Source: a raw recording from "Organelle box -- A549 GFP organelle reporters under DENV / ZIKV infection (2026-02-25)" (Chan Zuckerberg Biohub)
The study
Live A549 human lung adenocarcinoma cells, each well carrying one GFP-tagged organelle marker, were imaged in 3D every 6 h on a spinning-disk confocal in two uninfected wells, one Dengue-virus well and one Zika-virus well. The collection allows organelle markers to be compared between infected and uninfected cells over time.

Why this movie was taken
It is one of 18 uninfected control fields with this marker (wells A1 and B1); this one is from well B1. No virus was added. Left, grey: GFP-tagged EDC4, a marker for P-bodies, as the archive's maximum projection, which may not span the full cell depth; gamma 0.7, and the brightest parts can saturate. Right, grey: label-free phase of the same field, one plane, reconstructed from brightfield. 0.352 µm per pixel. Only 4 frames, at 0, 6, 12 and 18 h after the first frame; cells can move, divide or detach unseen between them. Contrast is fixed across the movies of this marker; bleaching, drift and focus are not corrected. Fields of one well may overlap and are not independent replicates. The field was not chosen for what it shows and may be uneventful.

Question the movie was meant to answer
Without infection, how do the GFP-EDC4 signal, and the number, shape and arrangement of the cells, compare across 18 h, as a baseline for the infected wells?

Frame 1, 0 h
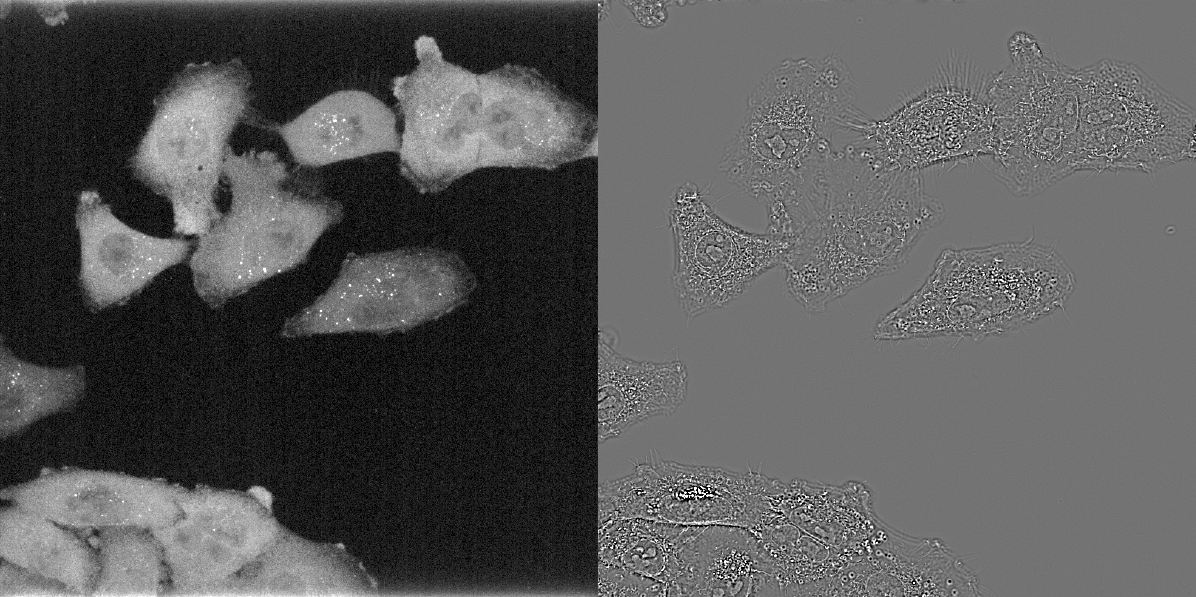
These A549 lung carcinoma cells carry GFP on EDC4, a scaffold that brings the decapping enzyme DCP2 together with its activator DCP1A (PMC9987799). From other work, mRNAs leaving translation gather with these proteins in P-bodies, condensates that exchange molecules with the surrounding cytosol, so their number and size shift with translation, stress and the cell cycle. Flaviviral RNA halts the exonuclease XRN1 (PMC5760640), and dengue and related viruses may interfere with P-body assembly (PMC10747610). These uninfected cells should show how much the system varies on its own.

At this moment EDC4 is split between two pools: a diffuse one filling the cytoplasm and thinner in the nucleus, and small bright P-bodies. P-bodies are richest in the isolated tapered cell, which holds about twenty although its diffuse EDC4 is among the lowest, and in the compact upper cell, where they crowd beside the nucleus. The triangular cell has a cluster on one side of its nucleus and its neighbour several near its lower margin, while several cells of the lower patch have almost none. Assembly therefore differs from cell to cell and does not simply follow the amount of EDC4.

The cells are spread and adherent, in a loose upper group and a packed lower patch with open substrate between them. Some taper to points or bear fine fibres, probably retraction fibres or filopodia, which suggests motility. Nuclei with nucleoli are visible in phase, and no complete cell is rounded as in mitosis. The bright knobs at a few edges are probably thick folds or blebs rather than EDC4 condensates.

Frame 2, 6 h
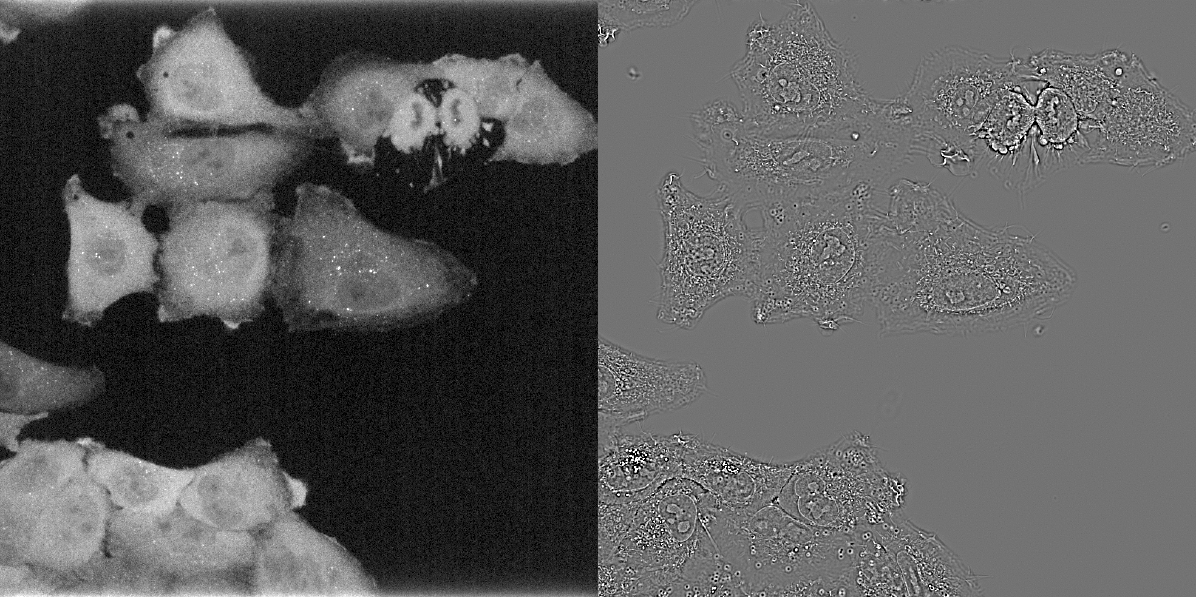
One cell in the upper group is dividing, caught late in cytokinesis. Two rounded daughters face each other across a deep furrow, probably still joined by a thin bridge, and each contains a curved band that excludes EDC4, most likely the separated chromosomes. Blebbed margins and fibres left on the substrate fit a mother cell that rounded up while staying anchored. The daughters' brightness probably reflects thickness in the projection rather than more EDC4.

EDC4 is almost entirely diffuse in these daughters, with only an occasional punctum. They sit where the left cell of the right-hand pair lay at 0 h, within its old outline, and that cell held about ten puncta, so it was probably the mother and lost its P-bodies on the way into division. In other human cells P-bodies disassemble before mitosis and begin to re-form late in cytokinesis, with fewer in the daughters than in the mother (PMC3534667), so this is probably normal cell-cycle loss. A virus-linked comparison must therefore allow for mitotic cells.

The formerly isolated cell has spread into a broad triangle and reached its neighbour, yet keeps about twenty P-bodies near its nucleus, as bright as before. Elsewhere bright puncta are already scarcer than at 0 h, and since this cell is unchanged, bleaching or focus alone is an unlikely cause. Other cells have also shifted and flattened, in line with motility.

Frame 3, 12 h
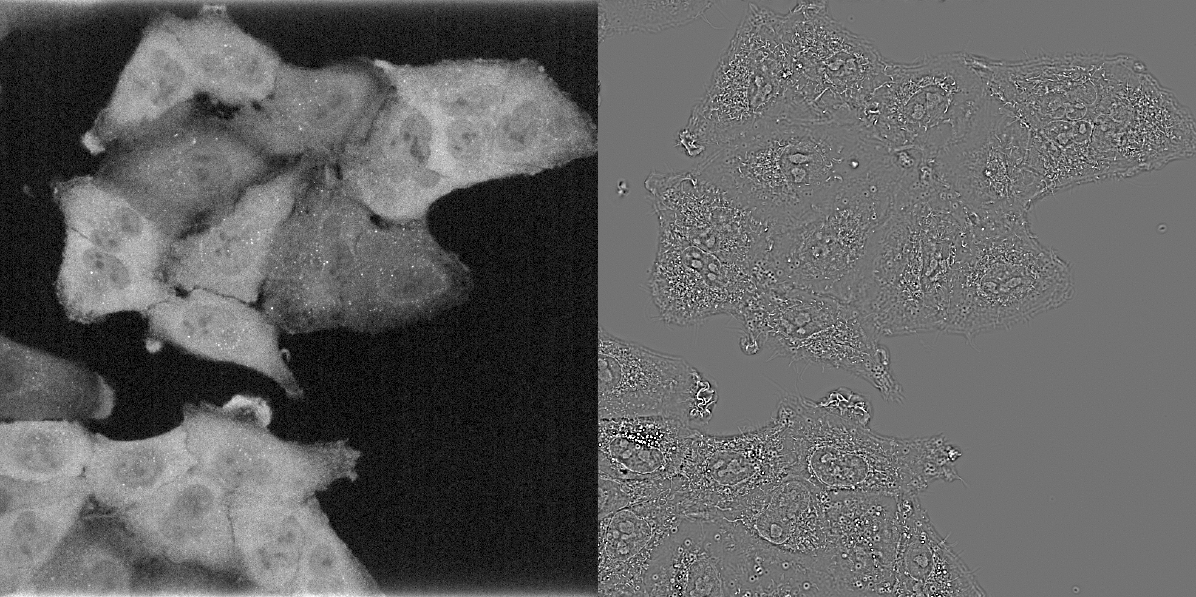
Several upper-group cells have probably divided unseen since 6 h. Paired nuclei or cells now occupy the places of the top cell, the left and middle square cells and the broad triangle, with thin new boundaries visible within some pairs. Migration could explain some of this, and the faint boundary in the triangle leaves binucleation possible. If these are sisters, each pair has rounded up, divided and respread within 6 h.

EDC4 puncta are present in both middle cells and around both nuclei of the former triangle. If these cells have passed through mitosis, this supports the reassembly suggested earlier. The triangle's puncta are smaller and more scattered than its previous cluster: about as many can be found, but fewer than half as many are bright. Across the field, too, bright puncta per covered area have about halved since 6 h, while diffuse EDC4 has barely dimmed. A wave of young daughters with small, newly formed P-bodies would explain this, though lineages cannot be followed.

The pair caught dividing is no longer rounded and has probably flattened into the right-hand sheet, where EDC4 remains mostly diffuse. The group is closing its internal gaps. Across the remaining open strip, the lower patch and the cell at its left now raise thick ruffles, and the patch extends a spiky margin into open substrate, so the facing edges are probably protruding.

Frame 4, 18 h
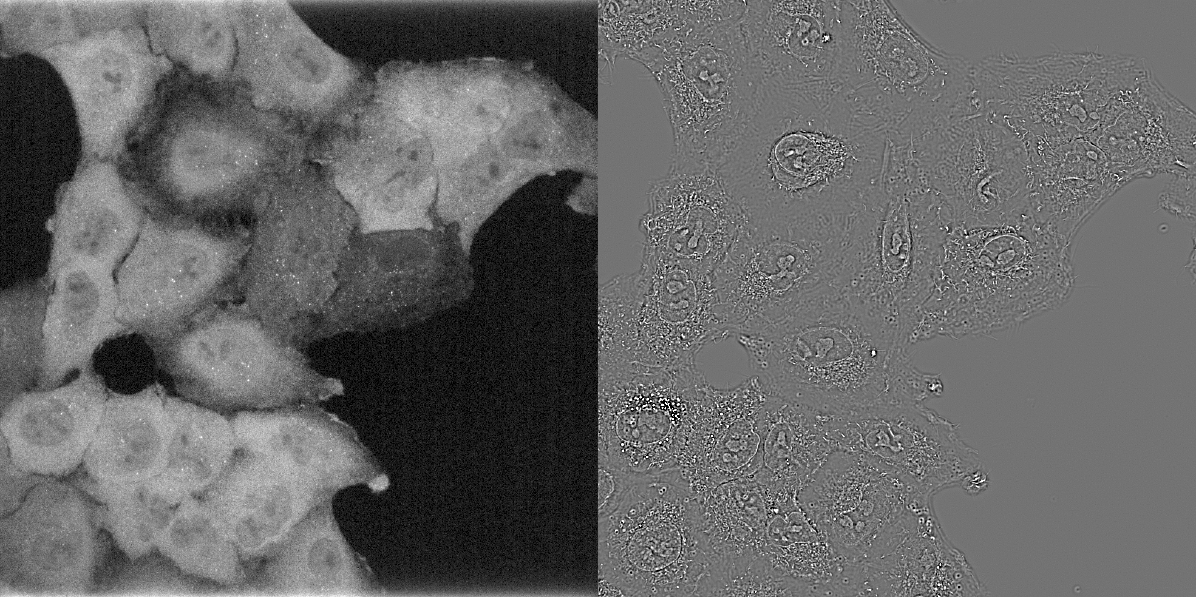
The two groups of cells have spread and moved until they meet, turning most of the gap between them into continuous contact around one small, smooth-edged, round opening about 21 µm across. The thick ruffles facing the gap are gone where cells now touch, while a bright knob remains at the lower patch's free tip. This fits contact suppressing protrusion; the round margin might reflect contractile tension, but actin is unlabelled. The lower patch is more crowded, through unseen divisions or cells moving in, and cells have come further into view at the upper left and at the right edge.

The former triangle now reads as two cells, each with its own nucleus and a clear boundary between them, making the binucleation suggested at 12 h unlikely.

EDC4 still forms P-bodies in a diffuse pool, with puncta near several nuclei and few in the left-hand pair. The upper middle cell and the one beside the opening look brighter centrally, probably because thick cell bodies sit within thin skirts. Over 18 h the cells have nearly doubled the area they cover, while bright puncta per covered area have fallen about fivefold and diffuse EDC4 by only about 15%. P-bodies therefore persist but most have become faint. The cause is not reported here; more recently divided cells, crowding and ageing medium are all possible.

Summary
EDC4 in these cells divides between a diffuse cytoplasmic pool and P-bodies, the condensates where, from other work, decapping factors gather with untranslated mRNA. At 0 h the A549 cells formed a loose upper group and a packed lower patch. Bright puncta were plentiful in the isolated cell and most of the upper cells, but sparse in much of the lower patch. At 6 h one cell was in late cytokinesis, its rounded daughters holding almost entirely diffuse EDC4, consistent with mitotic P-body disassembly. The isolated cell had spread, reached its neighbour and kept its P-bodies. By 12 h new pairs suggested several unseen divisions, the dividing cells had probably respread into the right-hand sheet, and puncta, mostly finer, were present in other probable daughters. By 18 h growth, migration and spreading had joined the groups around a small round opening. P-bodies persisted, but bright ones had become several times rarer.

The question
The movie answers this partly. Growth is clearest: the area covered by cells nearly doubles, from about 14,000 to 28,000 µm², and a rough count, including edge cells, rises from about 15 to about 27, through division and probably entry from outside. Cells go from separate, often tapered shapes to a nearly continuous, more polygonal sheet (0 versus 18 h), with mitotic rounding seen only at 6 h. EDC4 stays diffuse plus punctate in all four frames and varies between cells. Bright puncta fall from about 7.5 to 1.5 per 1000 µm² of cell, most of it by 12 h, while diffuse EDC4 falls about 15%. Two other uninfected fields, one from the other well, fall likewise, so the baseline is not flat. Bleaching alone should dim both pools alike; focus and incomplete depth could still contribute. A loss of P-bodies in infected wells therefore counts only against controls matched in time and density, with mitotic cells separated.

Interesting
Diffuse EDC4 level seems to be inherited. The isolated cell is dim at 0 and 6 h, at about 60% of its neighbours, and its probable daughters stay dim at 12 and 18 h, whereas the left-hand cell and its probable daughters stay brighter. Expression could be passed on, although thickness contributes. Confidence is moderate. Track lineages every few minutes and measure GFP against a volume marker.

P-bodies were most prominent when cells were sparse, and finer in the crowded 18 h sheet. Division could explain part of this, since in other human cells daughters hold fewer P-bodies than their mother and numbers rise again toward S phase (PMC3534667); density or nutrient depletion could also act. Confidence is moderate in the fall, low in its cause. Plate cells at several densities, refresh medium in some wells, and count endogenous P-bodies in fixed cells with DCP1A staining and a cell-cycle marker.

The opening at 18 h, roughly 21 µm across, is strikingly smooth and round where several cells meet. It could be closing under a contractile actomyosin cable, as epithelial gaps can (PMC4309897), or be held open by edge tension. Confidence in its shape is high, in the mechanism low. Image actin and myosin II live, cut the margin with a laser, and test whether a ROCK inhibitor alters closure.

